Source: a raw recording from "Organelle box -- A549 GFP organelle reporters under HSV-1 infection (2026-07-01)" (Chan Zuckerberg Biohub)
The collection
Live A549 human lung adenocarcinoma cells, each well carrying one GFP-tagged organelle marker, are filmed uninfected or infected with mCherry-tagged herpes simplex virus 1 (HSV-1) at MOI 3, on a spinning-disk confocal. For this marker there are 9 uninfected fields (well A3) and 16 infected fields (well B3). Fields of one well may overlap and are not independent replicates.

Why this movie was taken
It is one uninfected control field, not chosen for what it shows, so it may be uneventful. Top left: GFP-tagged SLC3A2, a plasma membrane marker, as a maximum projection that may not span the whole cell depth. Top right: label-free phase, one plane. Bottom left: the virus's mCherry channel, one plane; no virus was added here. Bottom right: Hoechst (DNA), one plane. There are 7 frames, at 0, 3, 6, 9, 12, 15 and 18 h after virus was added to the infected wells; cells can move, divide or detach unseen between them. Scale 0.351 µm per pixel. Fluorescence has fixed contrast and gamma 0.7, and the brightest parts can saturate. Bleaching, drift and focus are not corrected.

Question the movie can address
Without virus, what happens over 18 h to the cells, their membrane marker and their nuclei, as a baseline for the infected wells?

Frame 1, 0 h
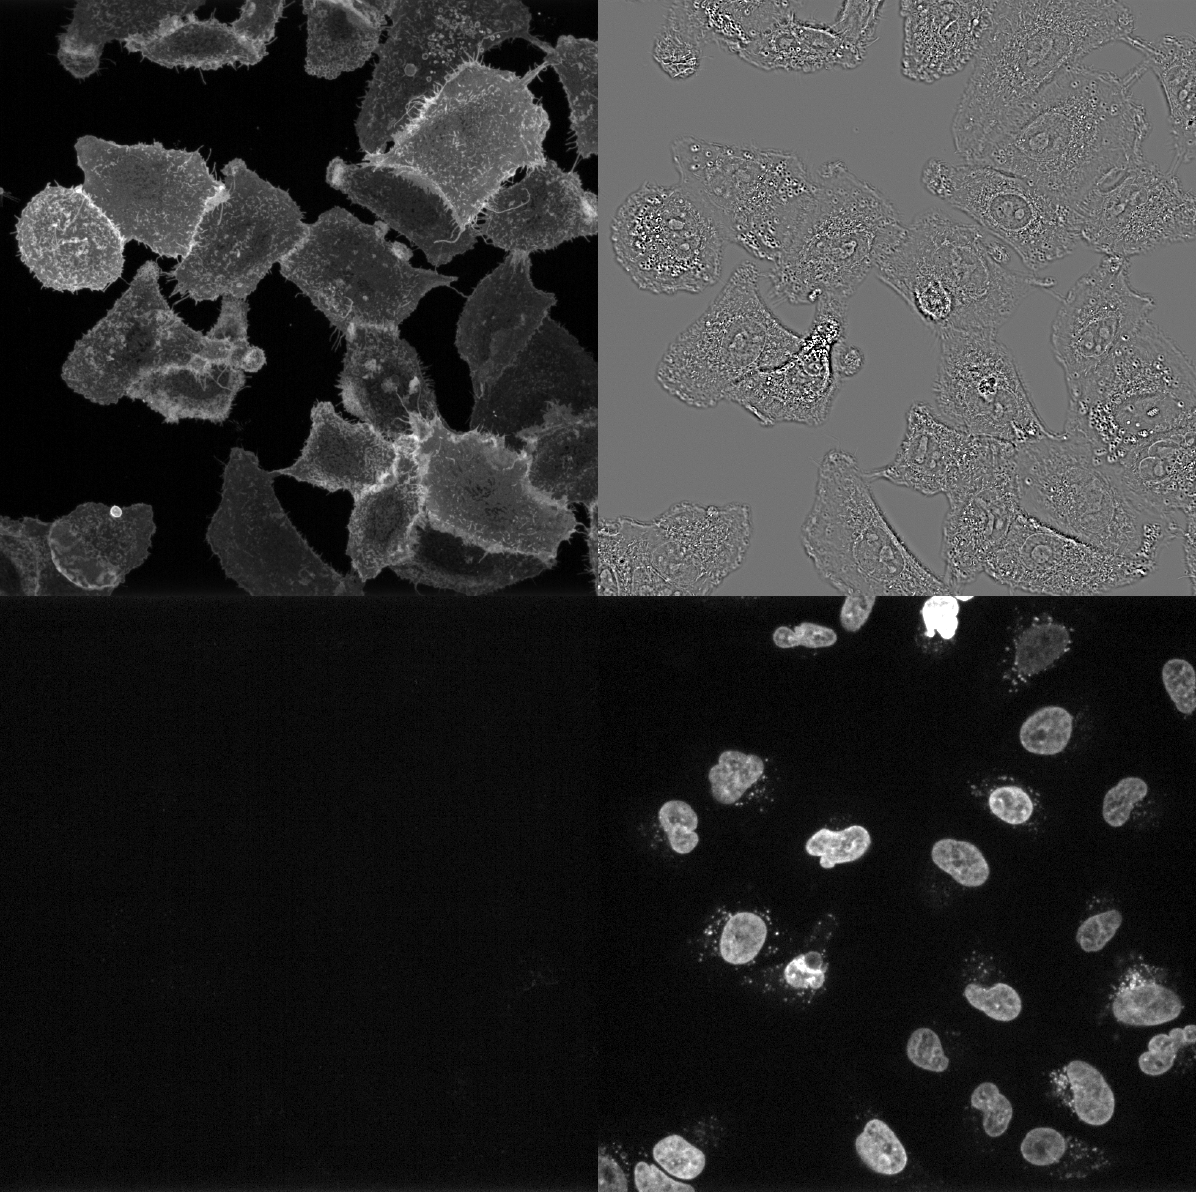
These A549 cells are an adherent, lung-derived epithelial cancer line, filmed here without virus to show how membrane and nuclei behave on their own. SLC3A2 (CD98 heavy chain) is a single-pass glycoprotein that, in other work, carries amino acid transporters such as LAT1 to the cell surface and associates with β1 integrin through its cytoplasmic and transmembrane parts [PMC3125211], linking nutrient uptake to adhesion. HSV-1 remodels membranes and enlarges and reorganises nuclei, so drift seen here cannot be blamed on infection.

At 0 h most cells are spread and attached in loose islands that cover about two thirds of the substrate. SLC3A2 outlines whole cells, fine spikes at their edges and contacts. Its level differs widely between neighbours, probably through uneven expression, although folded, upright or closely apposed membranes also look brighter. The bright, rounded cell at the island's edge has a two-lobed interphase nucleus, so rounding there is not mitosis.

Most nuclei are interphase, with dark nucleoli, but several are lobed or budded, which cytoskeletal forces or an unstable cancer genome could cause. One very bright, lobed nucleus, partly outside the view, is as large as its neighbours, so extra DNA or strong dye uptake fits better than shrinkage in death. Another is dense and carries a pale, round compartment about 7 µm wide; this still holds Hoechst signal well above the cytoplasm, so it is more likely a decondensed lobe or micronucleus than a vacuole. Hoechst puncta beside many nuclei are probably dye in lysosomes. The mCherry channel is essentially dark, as expected without virus.

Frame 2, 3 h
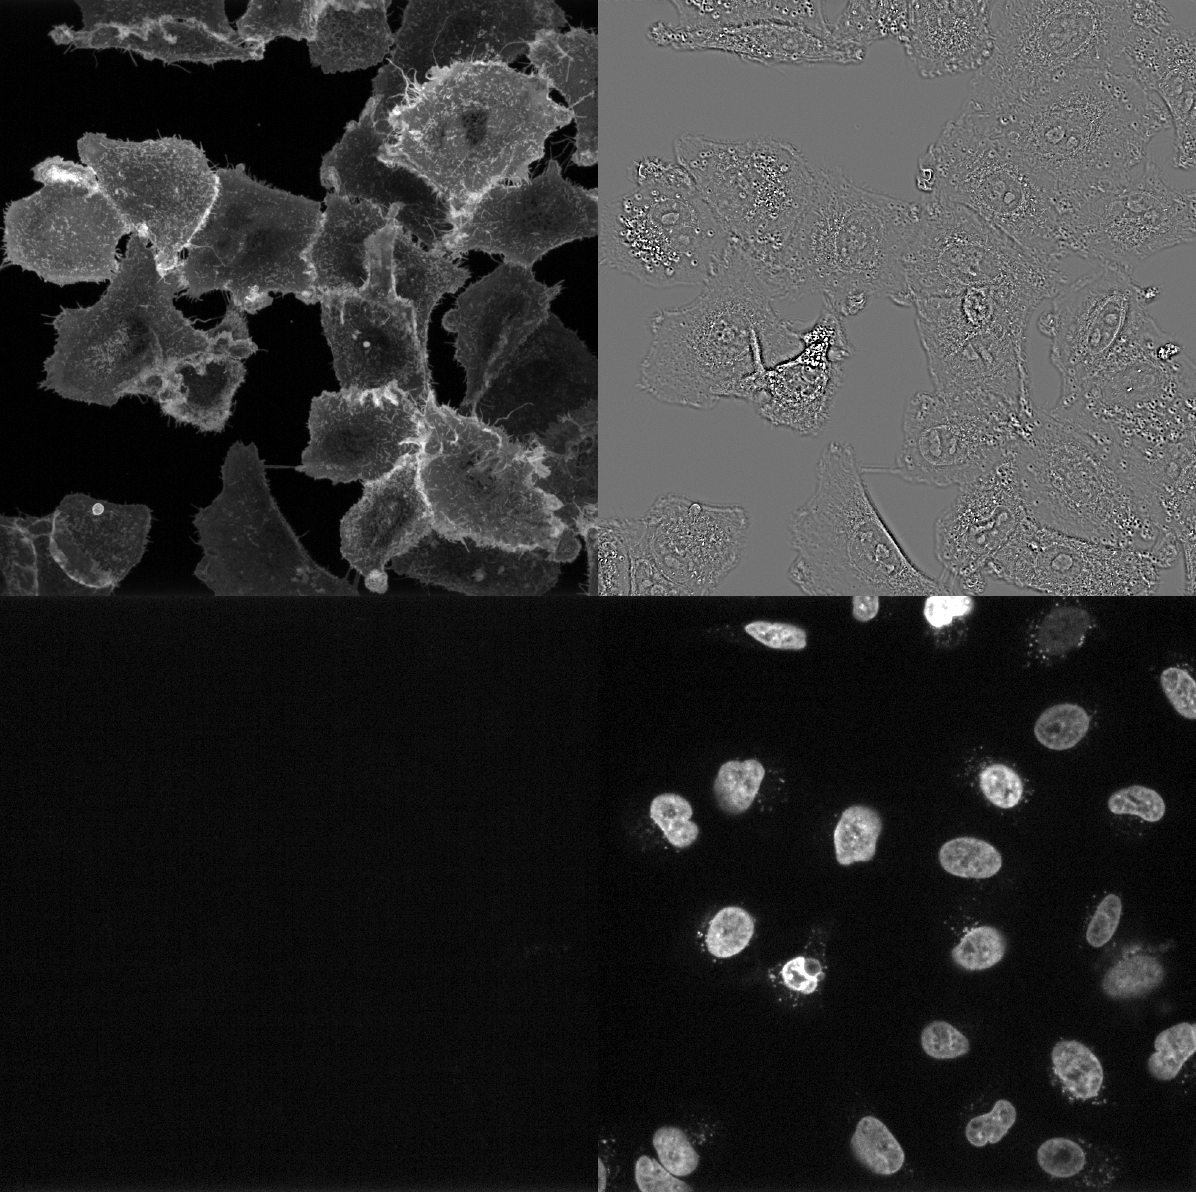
The cells are spreading and crawling while staying attached, raising their cover of the substrate from about 67 to 73%, and SLC3A2 remains on their surface and is brightest in folds and contacts. The rounded cell at the island's edge has flattened, its SLC3A2 signal over the body falling by about a third except in a bright ruffle along its margin, while its neighbour's changed little. The surface probably smoothed out as folds and spikes were taken up into spreading, so loss of the protein need not be involved. Neighbours have spread toward each other, narrowing gaps. Two separating cells remain joined by a thin, straight strand, probably a retraction fibre left as they moved apart.

Several lobed nuclei have become smoother or rounder, which suggests that cytoskeletal forces deform them, though the single Hoechst plane may miss or reveal lobes. The very bright, lobed nucleus is still partly out of view and its cell stays spread, making ordinary mitosis unlikely. The dense nucleus with the pale lobe now shows a dark gap within its chromatin, suggesting stress or early death. Its Hoechst rose only within the range of ordinary nuclei, and its cell remains attached. No division is evident, and mCherry stays dark.

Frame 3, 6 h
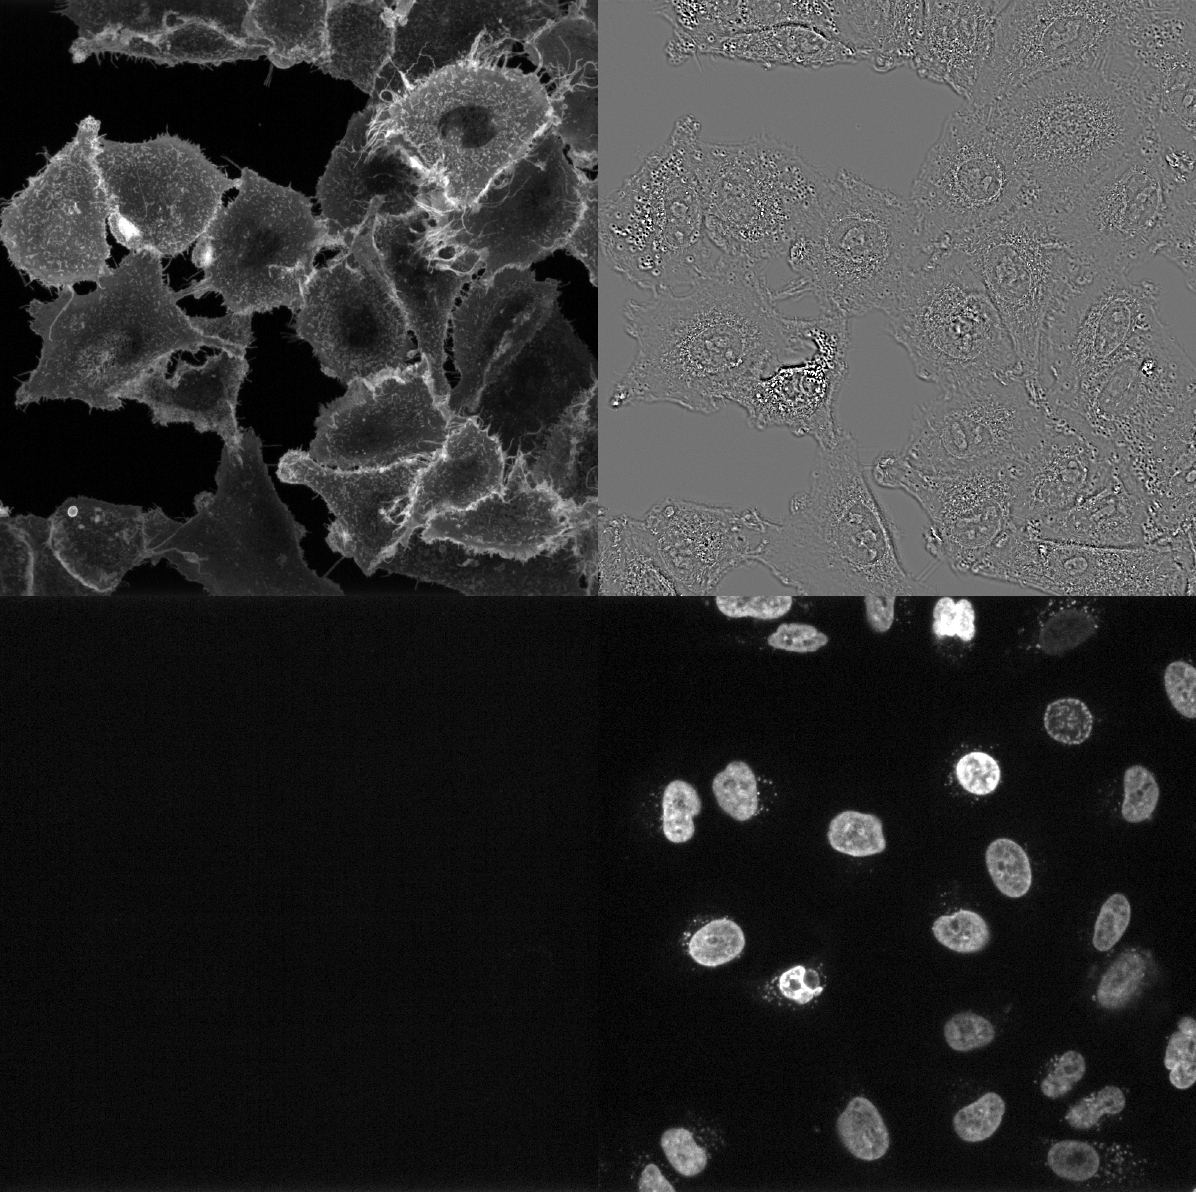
The uninfected cells are now probably cycling. Near the lower islands, one broad, SLC3A2-rich cell with one large nucleus has been replaced by two smaller, similarly labelled cells with smaller, irregular nuclei, each holding about 40% of the Hoechst signal the large one held in this plane. Division and re-spreading between frames fits best, though mitosis itself was not seen. One of the two daughters has a lobed nucleus.

The bright, spiky cell farther up is probably in prophase. Its chromatin has gathered into granules at the nuclear rim and inside, its nucleoli are no longer distinct in phase, and its edge has drawn in, leaving fibres. Early apoptosis is less likely because the cell remains attached and intact. HSV-1 also pushes chromatin to the rim [PMC5378911], so this pattern alone cannot identify infection.

The dense nucleus has kept its pale lobe and internal gap while its cell stays spread, which weakens early death. An elongated cell has crawled to touch that cell, and SLC3A2 remains at the surface.

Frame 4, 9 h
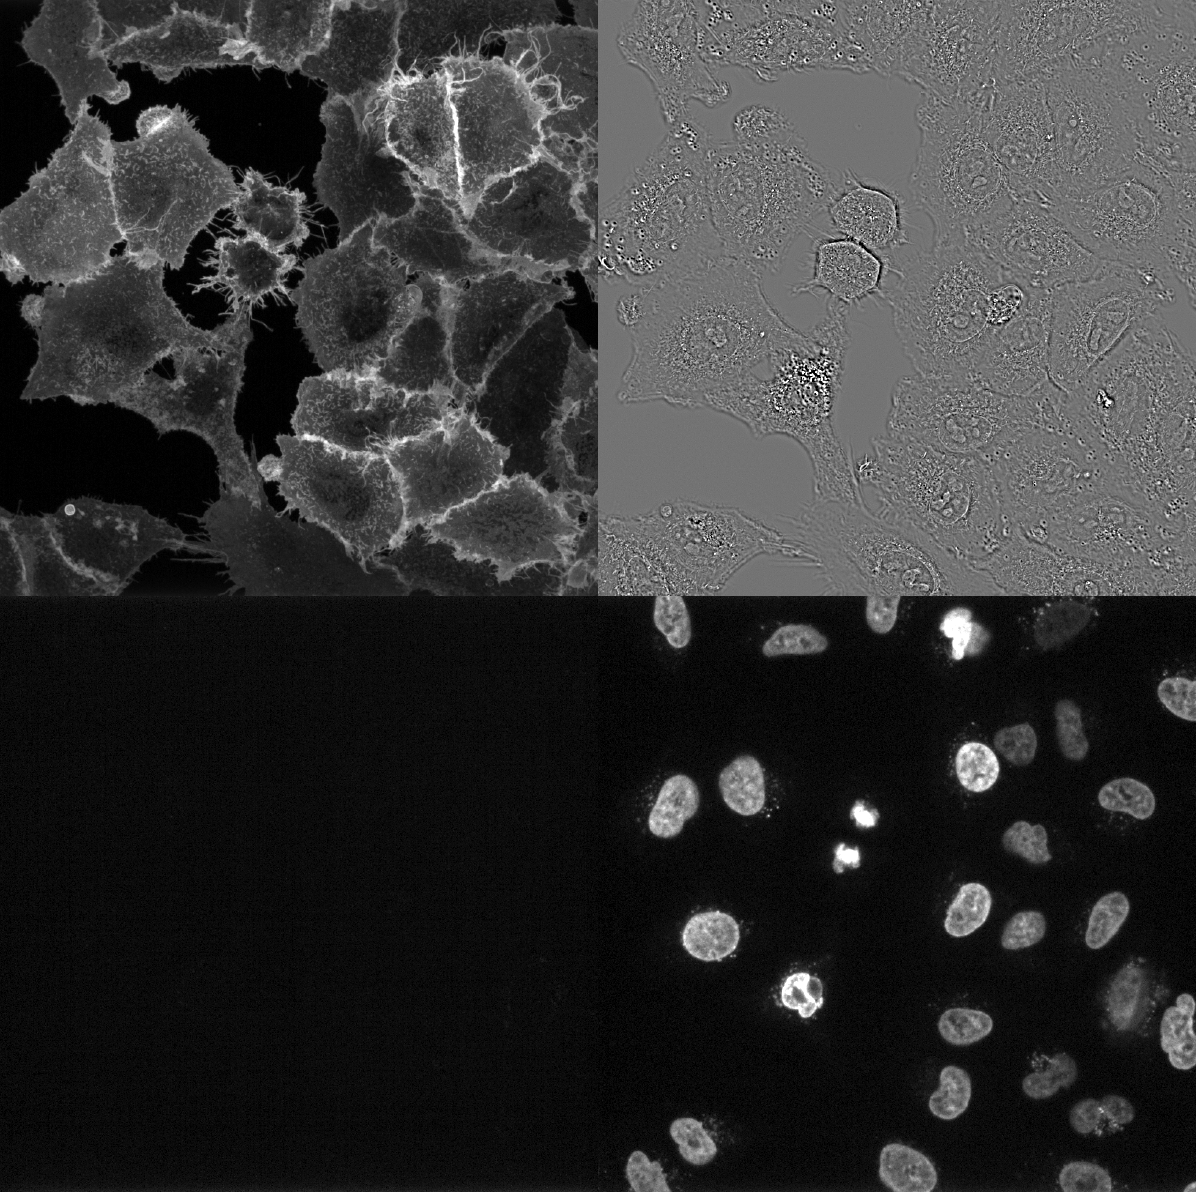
The uninfected cells are dividing, and two cells now show different stages. The spiky cell I called prophase has become two flattened cells, each with a smooth, dim interphase nucleus, so it completed mitosis and re-spread within 3 h. This supports prophase over early apoptosis. SLC3A2 is bright along the straight border between the daughters, where two membranes meet, although taller, folded membrane there could add signal.

A second cell, flat with an ordinary nucleus at 6 h, is now a pair of small, rounded cells, each holding one compact chromatin mass. They are probably in telophase or have just separated; their matching size and intact outlines argue against apoptosis. The SLC3A2-lined spikes are probably retraction fibres that keep them anchored. Just below the first pair, one nucleus is replaced by two smaller ones, each with about half its Hoechst signal in this plane, probably a third division that went unseen.

The dense nucleus with the pale lobe is unchanged in form, yet its cell has stretched a long process to its neighbour, further weakening early death. mCherry stays dark.

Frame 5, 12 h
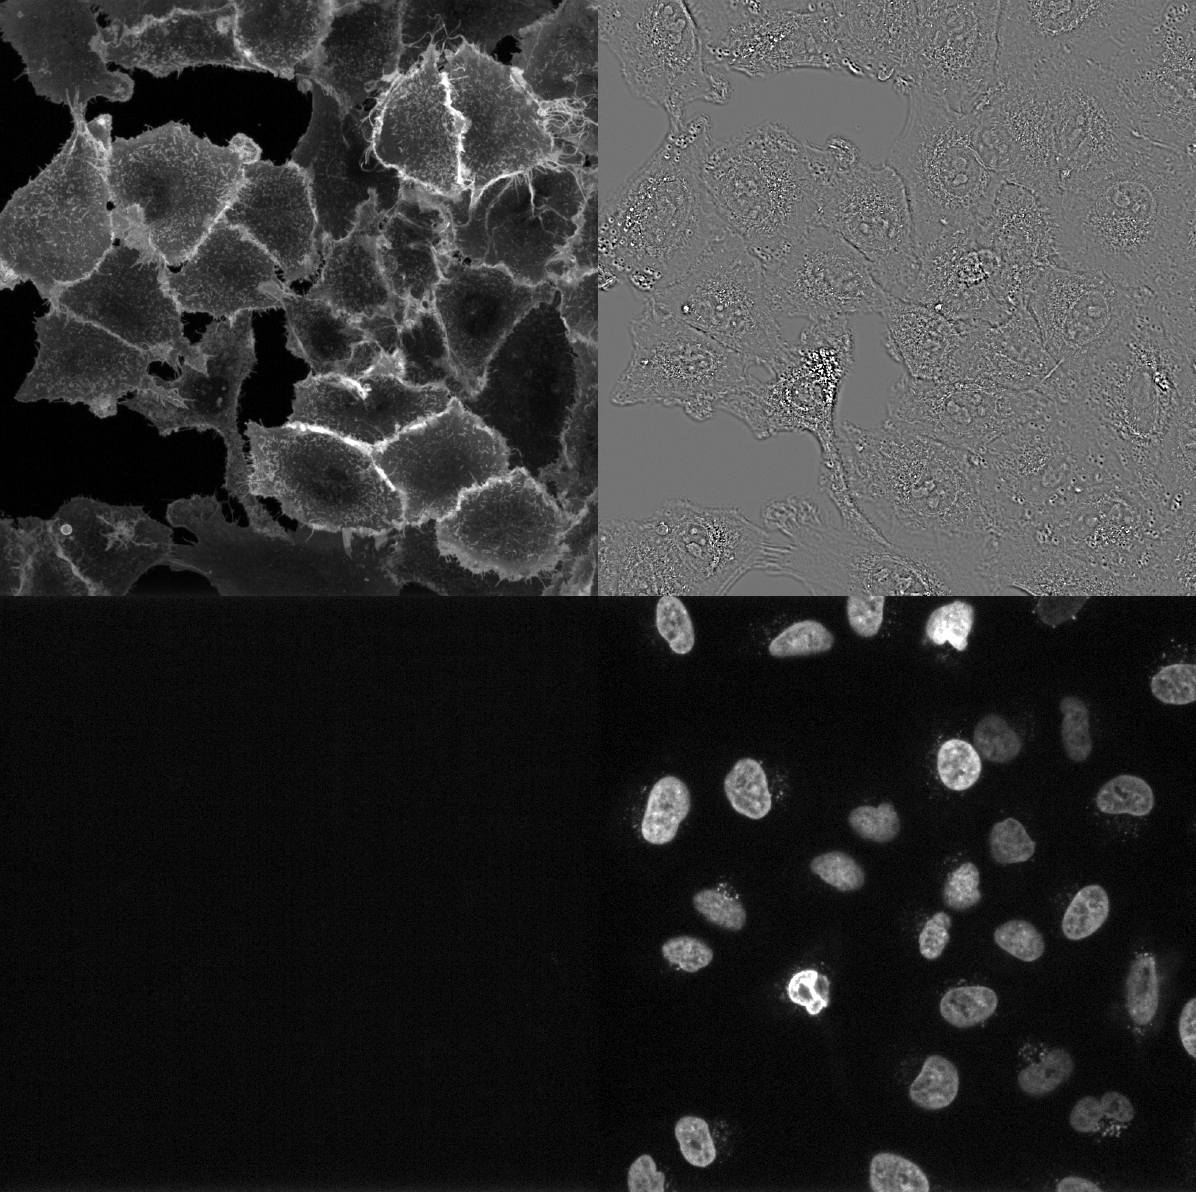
The uninfected cells keep dividing and quickly return to the spread state. The two rounded cells are now flat neighbours with smooth, dim interphase nuclei, confirming that they were late-mitotic sisters. They have re-spread into the space between two islands, with SLC3A2 along their new border and outer contacts.

Two more divisions probably went unseen. The broad cell with a large, round, granular nucleus at 9 h has been replaced by two cells with smaller nuclei and similar SLC3A2 levels, as expected if daughters share the mother's surface protein. To the right, one bright oval nucleus is replaced by two smaller ones. In both cases each new nucleus holds roughly a third to a half of the old one's Hoechst signal in this plane, as division predicts.

In the cell at the lower left corner, SLC3A2 puncta have gathered into a branched cluster beside the nucleus. This is probably an internal pool, such as endosomes, though folds of the upper surface could look similar in projection.

The dense nucleus with the pale lobe keeps its form and its cell has not divided, suggesting stable stress or arrest rather than rapid death. The very bright, lobed nucleus keeps its area, about 280 µm² in plane, in a spread cell, so it does not look like a dying one. mCherry stays dark.

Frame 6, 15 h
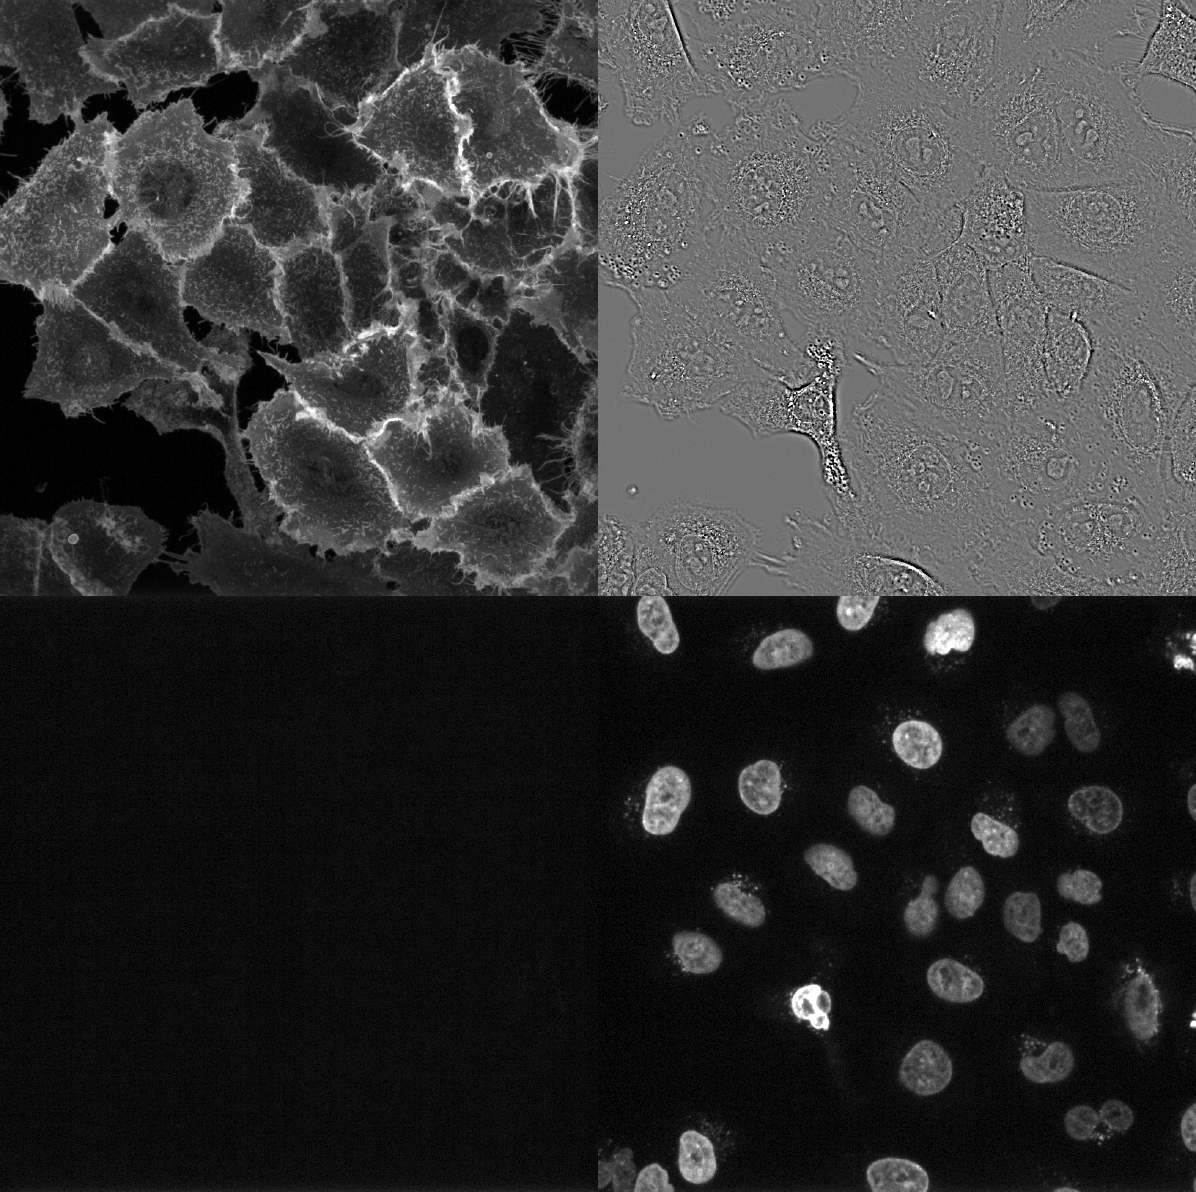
The uninfected cells keep dividing and migrating, and two cells cut by the right edge of the view have drawn in and are probably in mitosis. The upper one, flat with an ordinary nucleus at 12 h, has pulled back to a sharp-edged, granular body. It leaves rows of SLC3A2-lined retraction fibres across the cleared substrate and holds compact, very bright Hoechst masses. The lower one has left a fan of similar fibres beside a very bright Hoechst patch. Fibres anchoring the old footprint favour rounding for division, but with so little in view apoptosis is not excluded.

In the crowded centre, one large oval nucleus is replaced by two smaller, irregular ones, each with about two fifths of its Hoechst signal in this plane, probably an unseen division. Elsewhere, a dim SLC3A2 cell has spread into the upper gap, carrying its nucleus along. The older spiky-cell daughters keep their SLC3A2-rich border, and their nuclei have moved from about 28 to 17 µm apart.

The cell with the dense, pale-lobed nucleus has contracted its body into a tall, sharp-edged form, and granules have packed into the base of its process. Delayed death is plausible, though a thin skirt of the cell stays spread and attached. mCherry stays dark, so contraction and condensed chromatin alone cannot identify infection.

